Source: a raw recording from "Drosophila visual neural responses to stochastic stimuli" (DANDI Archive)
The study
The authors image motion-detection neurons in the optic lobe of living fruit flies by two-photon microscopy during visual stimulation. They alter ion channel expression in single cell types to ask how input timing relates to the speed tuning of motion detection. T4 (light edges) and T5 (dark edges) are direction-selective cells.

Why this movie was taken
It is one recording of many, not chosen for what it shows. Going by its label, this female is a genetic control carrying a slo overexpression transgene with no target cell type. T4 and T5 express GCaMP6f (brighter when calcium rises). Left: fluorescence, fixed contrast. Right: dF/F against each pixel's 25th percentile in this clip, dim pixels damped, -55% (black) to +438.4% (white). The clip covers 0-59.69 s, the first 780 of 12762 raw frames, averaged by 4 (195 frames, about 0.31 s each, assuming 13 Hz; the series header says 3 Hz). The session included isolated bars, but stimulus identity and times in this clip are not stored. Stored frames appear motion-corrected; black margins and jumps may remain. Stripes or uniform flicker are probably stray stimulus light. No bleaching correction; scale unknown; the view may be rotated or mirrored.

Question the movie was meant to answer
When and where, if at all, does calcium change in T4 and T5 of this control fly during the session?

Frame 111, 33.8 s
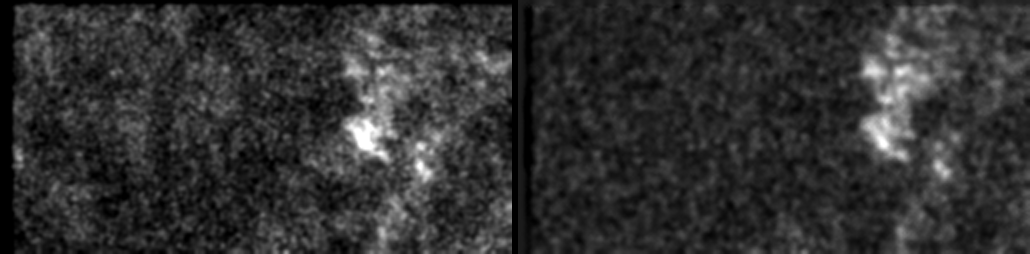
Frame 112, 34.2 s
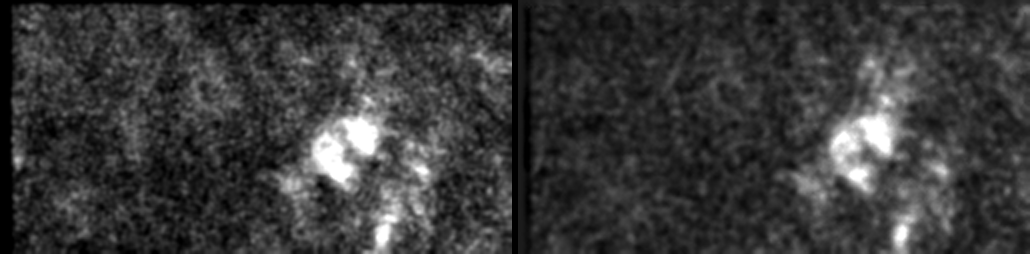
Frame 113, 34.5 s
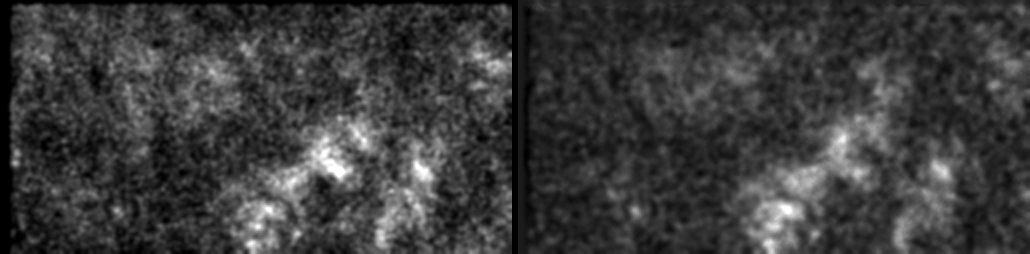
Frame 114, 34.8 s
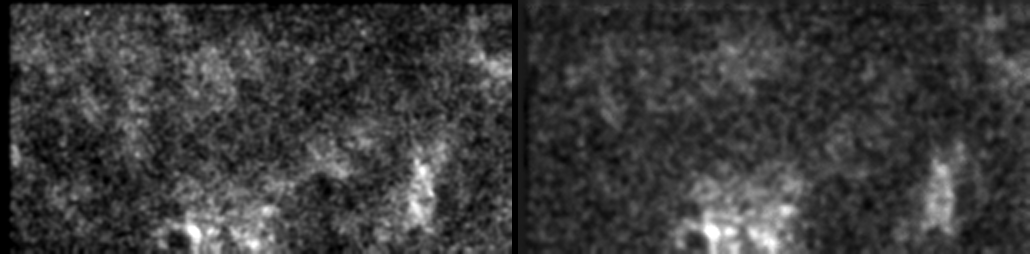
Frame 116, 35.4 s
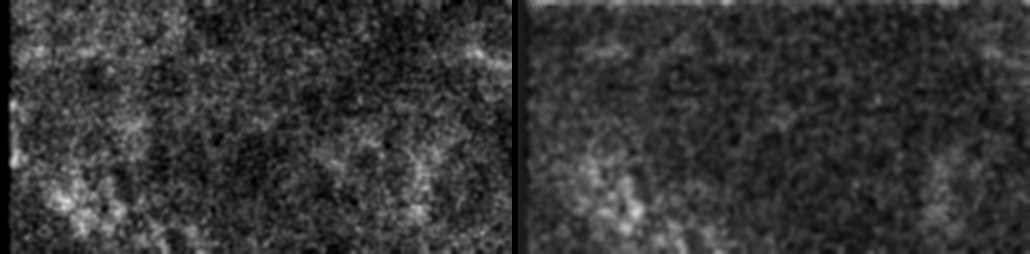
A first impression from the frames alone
The dense central cluster prefers the third and fourth waves, and other sites prefer the first two. In the frames, the central cluster is among the strongest sites at 34.2 and 46.8 s, when activity travels inward and across. It is only modest at 10.2 s and is not the main site at 12.3-12.9 or 24.9 s, when the order is roughly reversed. The compact outer group does the opposite in part: it is very strong at 11.7-12.3 s and weaker at 34.8 s. From established knowledge, each T4/T5 subtype prefers one direction and projects to one lobula plate layer. My inference is that this plane holds sites of opposite preference side by side, so direction selectivity might be readable in a control fly without stimulus records. Two waves per direction are few, and depth shifts could change a site's gain.

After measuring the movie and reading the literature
Opposite sweeps light up neighbouring motion-cell bands
In this fly's motion-detecting cells, activity sweeping one way lights up one curved band and activity sweeping back lights up a neighbouring band; four of five other flies show matching site preferences, as expected from the known layering of these cells by preferred direction.

The decisive test could not be run: the stimulus log is missing, and the clip holds two waves one way followed by two the other, so direction is confounded with time. What follows rests on four waves per fly.

T4 and T5 cells each prefer one direction of motion, and their axons end in one of four stacked lobula plate layers. The first reader proposed that this control recording shows sites of opposite preference side by side. For the central cluster and the group below it, that holds.

Waves 1 and 2 travel left to right; waves 3 and 4 travel right to left. The cluster rises by 81 and 82 raw units in the first two and by 341 and 192 in the last two; the lower-centre group does the reverse (435, 252, 112, 24). Without hand-drawn regions, tiles given a preference from waves 1 and 3 kept it in waves 2 and 4 in 47 of 48 cases. The pixel version gives r=0.63, above every one of about 2000 rolled maps, and survives without registration or clipped pixels. The two arcs lie 33-37 raw pixels apart.

One part fails. The compact outer group follows waves 1 and 3 (401, 288), not 2 and 4 (68, 33): it prefers the first pass of each epoch. In four other flies a lower-left band does likewise, and in five of five flies measured dark pixels stay raised between an epoch's two waves. I infer a bright edge, then a dark one, with T4 answering brightening and T5 darkening, but order within the epoch would look the same.

Other flies: preference repeats in four of five (44/50, 33/35, 28/30 and 36/41 tiles) and fails in the fifth (8/21), where registration is poor and the arc offset has the opposite sign in second passes. Travel reverses cleanly in all four waves in only three of five. In three flies the two first passes resemble each other more than the same-direction pair does, so many sites respond to both directions of the first wave.

Adaptation would dim sites rather than shift the active arc sideways as travel reverses; slight axial movement is not measurable, though anatomy away from the activity stays matched. I put the layer explanation at 87%. Seen: the swap of arcs. Untested: layer identity and cause.

None of this is new. The nearest paper opened, PMC5047565, mapped direction-specific sublayers in these terminals; PMC5582866 states the layer and polarity rules; PMC8769539 maps them with GCaMP6f and edges. The source paper could not be opened. What remains is practical: preferences can be read from five of six unlabelled clips.

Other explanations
1. History, adaptation or time in the session (about 5%). Not excluded by design. Against: simple adaptation would dim the same sites, whereas the active arc shifts about 21-33 px in second passes together with reversal of travel in this movie and 3 others.

2. Axial or in-plane movement (about 4%). For: w4 has shifts and frames 154-155 are displaced; inside the cluster box the template match falls during waves (0.58-0.74 at several frames), though activity itself would do that. Against: away from the activity, the left half still matches at 0.85 and 0.76 in frames 111-112, 0.80-0.82 in 152-153 and 0.85-0.88 in 42-43, close to rest (0.81-0.92); the unregistered result is the same. Small axial shifts cannot be measured.

3. Edge polarity rather than direction (about 3% for the cluster; favoured for the outer group). Cluster pass index 0.21 against outer 0.75.

4. Display, averaging or clipping artefact (about 1%). Averaging four frames blurs timing but cannot make sites swap by direction; left-panel values, not the dF/F panel, were used; r=0.57 without clipped pixels. The first-minute excerpt does cause the order confound.

5. Retinotopy alone. Against: the arcs share columns (33-48 matched columns) with opposite timing.

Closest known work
PMC5047565 (opened in part), the nearest: two-photon calcium maps of T4/T5 terminals show gratings in the four cardinal directions activating specific lobula plate sublayers. Same: opposite directions in separate sublayers of one plane. Differs: GCaMP5, gratings, known stimuli. What is left as new: nothing biological.

PMC5582866 (opened in part): states, citing Maisak 2013, layer 1 front-to-back, layer 2 back-to-front, T4 to brightness increments and T5 to decrements. Same: it predicts both axes. Differs: known local stimuli.

PMC8769539 (opened in part): GCaMP6f T4/T5 terminals, ON and OFF edges in many directions; layers A and B tuned to broadly opposite directions, retinotopic. Same: indicator and sites, and probably stimulus class. Differs: records known, single-terminal ROIs.

PMC7240302 and PMC5997761 (not opened; abstracts): four subtypes, axons in one layer each.

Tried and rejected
In-plane motion as the cause (not supported). Clipping (not the cause). Pass order as the cluster's main axis (index 0.21 against 0.53 for direction). Direction selectivity of the outer group (rejected in favour of first-pass preference). 'All lower-edge groups are opposite' (lower left sides with the cluster, far left is neutral). Replication in 15983422 failed. Weaker repeats in first passes: arc offset w1-w3 only 10.1 px in 15982437 and 9.5 px in 15982496. Dark-pixel level not computable for 15982614. Not possible: the 12762-frame test with many repeats and shuffled labels, and a direct measure of axial shift.

